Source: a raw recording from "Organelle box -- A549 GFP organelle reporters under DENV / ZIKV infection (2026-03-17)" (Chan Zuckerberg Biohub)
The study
Live A549 human lung adenocarcinoma cells, each well carrying one GFP-tagged organelle marker, are imaged every 6 hours in two uninfected wells, a Dengue-virus well and a Zika-virus well. For this marker there are 17 uninfected fields (wells A5, B5), 9 Dengue (C5) and 9 Zika (D5).

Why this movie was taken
It is one uninfected control field, from well A5, for comparison with the infected wells. Left panel: GFP-tagged G3BP1, listed as a stress-granule marker, as a spinning-disk maximum projection that may not span the cells' whole depth. Right panel: label-free phase of the same field, one plane. There is no nuclear, membrane or infection channel. There are only 5 frames, at 0, 6, 12, 18 and 24 h after the first, so cells can move, divide or detach unseen between frames. Scale 0.353 µm per pixel. Fluorescence is reduced in size and shown with gamma 0.7 and fixed contrast; the brightest parts can saturate. Bleaching, drift and focus are not corrected. Fields of one well may overlap and are not independent replicates. The field was not chosen for what it shows.

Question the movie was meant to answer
How is G3BP1 distributed in uninfected cells, and do its distribution, cell shape or cell number change over 24 h?

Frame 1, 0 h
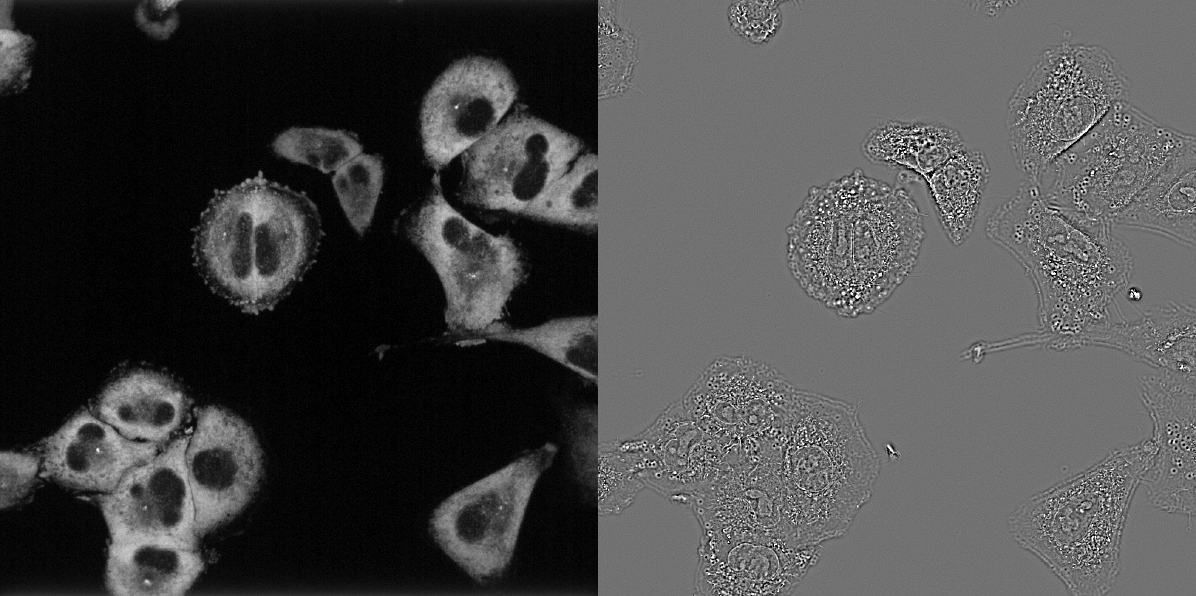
These A549 cells, an epithelial line from lung adenocarcinoma, carry GFP-tagged G3BP1, an RNA-binding protein. In other work, stress or viral RNA sensing stalls translation initiation, releasing mRNAs from polysomes; G3BP1 binds this exposed RNA and helps condense it into stress granules. Flaviviruses such as Dengue and Zika can blunt that response (PMC6613768), so this uninfected field sets the baseline for what G3BP1, cell shape and cell number do without virus.

At this point the cells look largely unstressed: G3BP1 is spread through the cytoplasm and mostly excluded from the nuclei, which stand out as dark ovals. Several cells hold one or a few small bright puncta, but none shows the many large granules, with a depleted surrounding cytoplasm, expected of a strong stress response. Without a second granule marker, these puncta could be small granules or other G3BP1 accumulations.

The cells sit in sparse islands with open substrate between them, and some send out long processes. One rounded body, fringed with small protrusions, has two elongated nuclei side by side. G3BP1 fills the strip between them, as it would in one binucleate cell, but the label-free view shows a thin straight line along that strip, as expected where two cells press together and overlap. They are probably two tightly apposed cells, perhaps recent daughters, though a binucleate cell is not excluded. Other cells have lobed or paired nuclei, and one may have a micronucleus.

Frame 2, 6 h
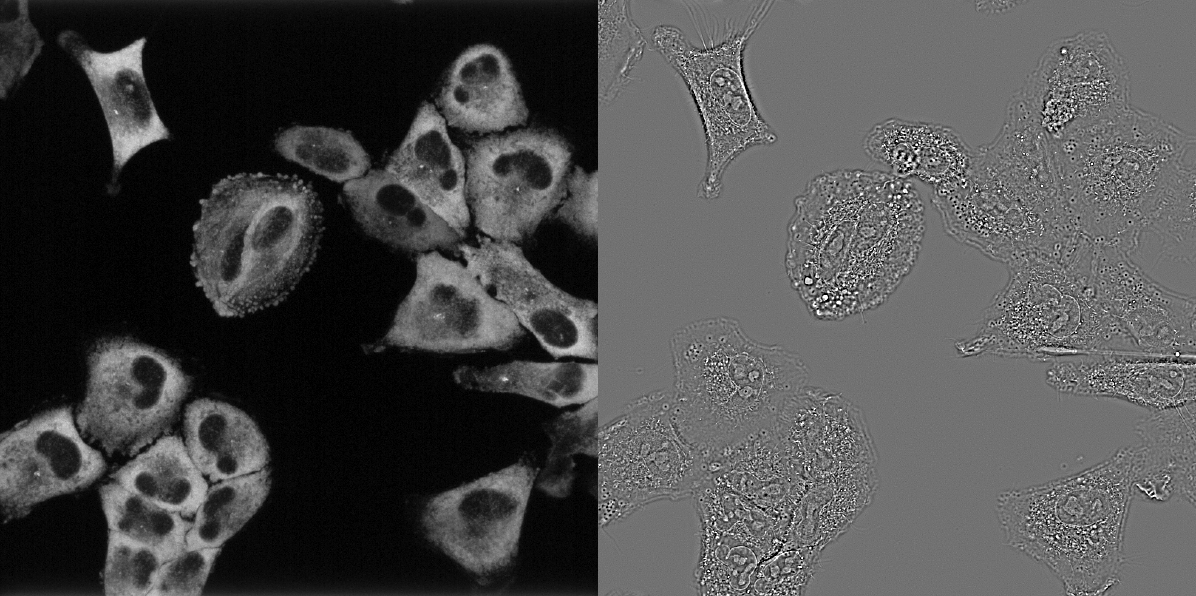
Without virus, the cells keep migrating, spreading and probably dividing while G3BP1 stays soluble. It still fills the cytoplasm and avoids the nuclei, and most cells hold no more than a few small puncta, often beside the nucleus. Nothing indicates a spreading stress response.

The islands have changed more. The lower-left one now holds more, smaller cells packed tightly together, best explained by unseen divisions. The right-hand group has also gained cells and now touches what was an isolated pair, probably because one member spread toward it; migration and division cannot be separated over six hours. A bright, angular cell with trailing processes now lies at upper left, perhaps the rounded cell formerly at the edge, now spread.

The paired nuclei still share one smooth outline, but their G3BP1-rich strip now curves around one nucleus, and a thin line in the label-free view still lies between them. Two closely overlapping cells, or one partly enclosing the other, fit this better than one cell with two nuclei. A shared outline says little about how recently they divided, since daughters can stay pressed together. The margin still bears many small G3BP1-containing protrusions.

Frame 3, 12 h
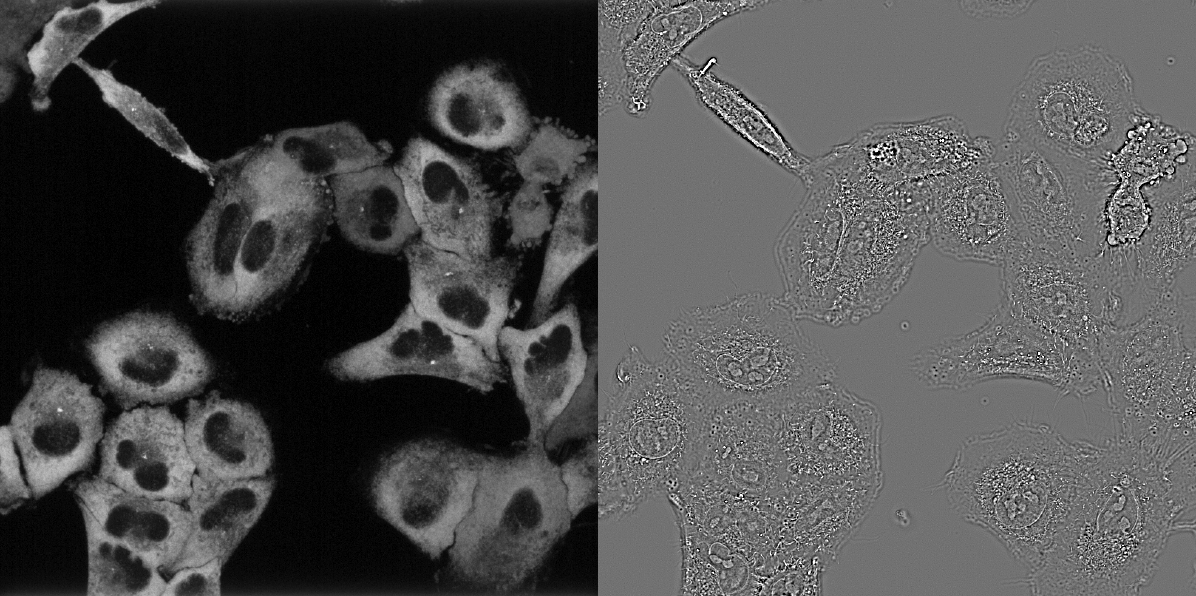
The uninfected cells are still spreading, making contacts and dividing, with no sign of a stress-granule response. G3BP1 remains diffuse and largely excluded from nuclei. Several cells carry just one or two puncta beside the nucleus, in a slightly dimmer zone where crowded organelles probably displace cytosol. So few, so consistently placed, they look more like a local accumulation, perhaps near the centrosome, than scattered stress granules, though no second marker tests this.

In the right-hand group, two small, blebbing, strongly refractile cells joined by a narrow neck are probably daughters in late cytokinesis; a dying cell breaking up is less likely but possible.

The paired-nucleus body has flattened and lost many of its marginal protrusions, while a neighbour has spread against its top and a spindle-shaped cell now touches it. Its nuclei lie side by side again. A fine dark line in the G3BP1 signal now extends below them, and the label-free view shows a sharp curved edge between them, so two apposed cells are increasingly likely. The lower-left island has kept much the same arrangement.

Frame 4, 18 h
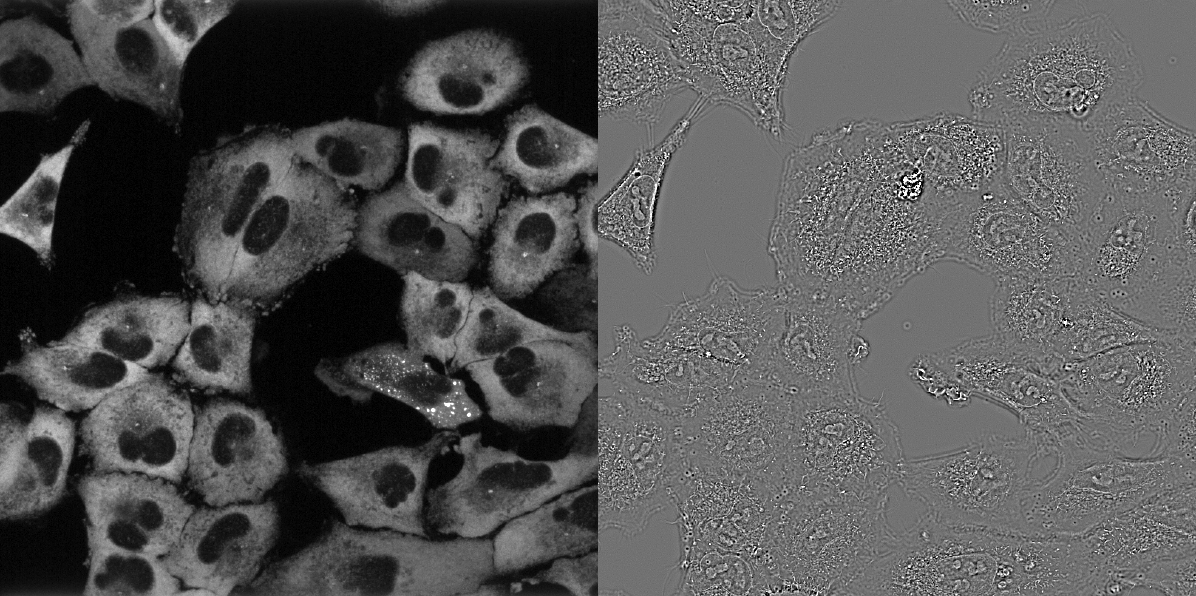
One uninfected cell has now condensed its G3BP1 on its own, probably a stress-granule response. In the cell tapering into the central gap, probably the tapered cell seen there at 12 h although its nucleus no longer looks lobed, G3BP1 has gathered into some 50 to 80 bright cytoplasmic puncta, mostly about 1 µm across. Toward the narrow end the cytoplasm between them is less than half as bright as in the 12 h cell, as expected if soluble protein condensed with stalled mRNAs, though a thin cell end would also look dim. The broad end, with the largest puncta, is about as bright between them as its neighbours. The narrow end is knobbly and refractile, so the cell may be injured or simply retracting. Its neighbours keep diffuse G3BP1 with few puncta, which argues against a well-wide stress; the trigger is unknown. Without a second marker other assemblies remain possible, including the small G3BP1 bodies that A549 cells form when RNase L is activated (PMC10830107).

Where the blebbing pair was, two well-spread cells now lie, supporting late cytokinesis rather than death. The lower-left island has gained a cell near its top, probably by division, and has met the paired-nucleus body. That body now shows a dark seam running from between its nuclei to its margin, as expected of two tightly apposed cells.

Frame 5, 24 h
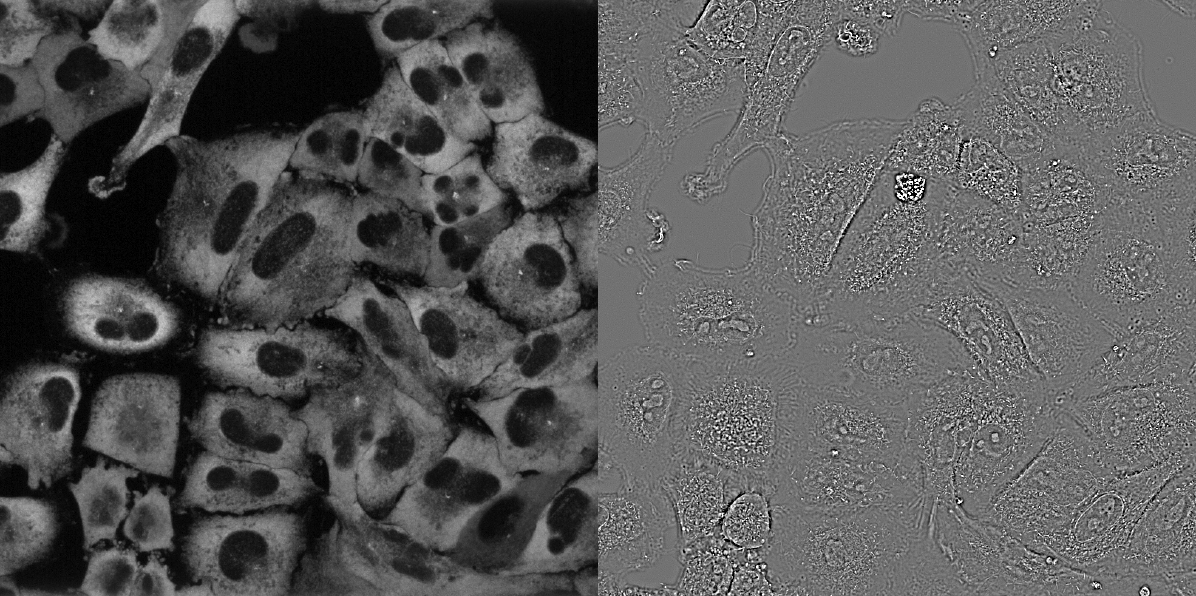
The uninfected cells have kept multiplying and spreading, so the central gap is now largely filled and the islands have merged, with immigration probably contributing. Above that gap, four small cells with weak G3BP1 signal lie where two larger weakly labelled cells lay at 18 h; expression level acts as a rough family mark, so both have probably divided. G3BP1 remains diffuse, with only occasional puncta near nuclei. The granule-bearing cell can no longer be identified: cells where it lay have mostly diffuse G3BP1. Its granules may have dissolved, as arsenite-induced granules do within about 3 h of recovery (PMC8976915), or the cell may have moved or detached.

In the lower-left island, small, jagged-edged cells with unusually grey nuclei are probably recent daughters, still thick or not yet fully excluding G3BP1 from re-forming nuclei. Beside them, a square cell has lost its dark nucleus: its vague centre is about three-quarters as bright as its cytoplasm, against under a fifth in settled neighbours, and the label-free view shows no nuclear outline. Fine lines, like retraction fibres, fan from its straight edge across the gap. Early mitosis with nuclear-envelope breakdown could explain this, although the cell has not rounded and its nucleus may simply lie out of focus.

A continuous border now separates the paired nuclei into two cells. Over 24 h, this control shows growth and crowding without a sustained, field-wide stress-granule response.

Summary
G3BP1 is an RNA-binding protein. In other work, stalled translation exposes mRNA that G3BP1 binds and condenses into stress granules; while translation runs, it stays mostly soluble. In these uninfected A549 cells it is diffuse in the cytoplasm and largely excluded from nuclei from 0 to 24 h, with only occasional puncta in many cells, often beside the nucleus.

The population changes far more. Sparse islands at 0 h gain cells and contacts by 6 and 12 h, and merge across most of the central gap by 24 h. A blebbing, narrow-necked pair at 12 h, with two spread cells in its place at 18 h, is probably one division; two weakly labelled cells at 18 h give way to four by 24 h, probably two more. A round body with two nuclei at 0 h, already crossed by a fine line, spreads and resolves into two bordered cells by 24 h.

At 18 h a single cell carries many bright granules, with dimmed cytoplasm toward its narrow end, probably a local stress response. It cannot be identified at 24 h.

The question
The movie answers this partly. G3BP1's usual distribution is clear: diffuse and cytoplasmic in all five frames, with no sustained, field-wide granule response. The exception is one granule-rich cell at 18 h, so granules alone do not prove infection. Three other uninfected fields show no comparable cell, whereas in one Zika and one Dengue field granule-bearing cells appear by 12 h and become more numerous by 24 h. Cell shape changes through spreading, retraction and crowding (0, 12 and 24 h). Cell number roughly doubles by eye, from about 20 to just over 40, including cells cut by the edges, and the area showing G3BP1 signal rises from about 28 to 73% of the field; division and immigration cannot be separated at 6 h intervals. Without a second granule marker, puncta remain unidentified, and brief granule episodes could be missed. These few fields cannot set the control frequency, and this one alone cannot show any viral effect.

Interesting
1. One cell forms granules while its neighbours do not (18 h). Its knobbly, refractile end suggests local injury or retraction, but the trigger is unknown. I am fairly sure of the granules, less sure they are stress granules: A549 cells also form small G3BP1 bodies when RNase L is activated (PMC10830107), and these, unlike stress granules, do not depend on phosphorylated eIF2α (PMC7008361). Minute-scale imaging, staining for TIA1 and phosphorylated eIF2α, and cycloheximide, which should dissolve only stress granules, would test this.

2. The paired nuclei probably belong to two tightly apposed cells throughout, perhaps daughters slow to part: a fine line lies between them at 0 h in the label-free view, and the border sharpens at 18 and 24 h. Their origin is open. A membrane marker, three-dimensional imaging and a midbody label would show whether they are sisters.

3. At 24 h, four small, jagged cells lie together in the lower-left island. They could be two daughter pairs from nearly synchronous divisions, perhaps of sister cells, or shrinking, damaged cells. Confidence is low to moderate; lineage tracking with a chromatin label and a caspase reporter would decide.

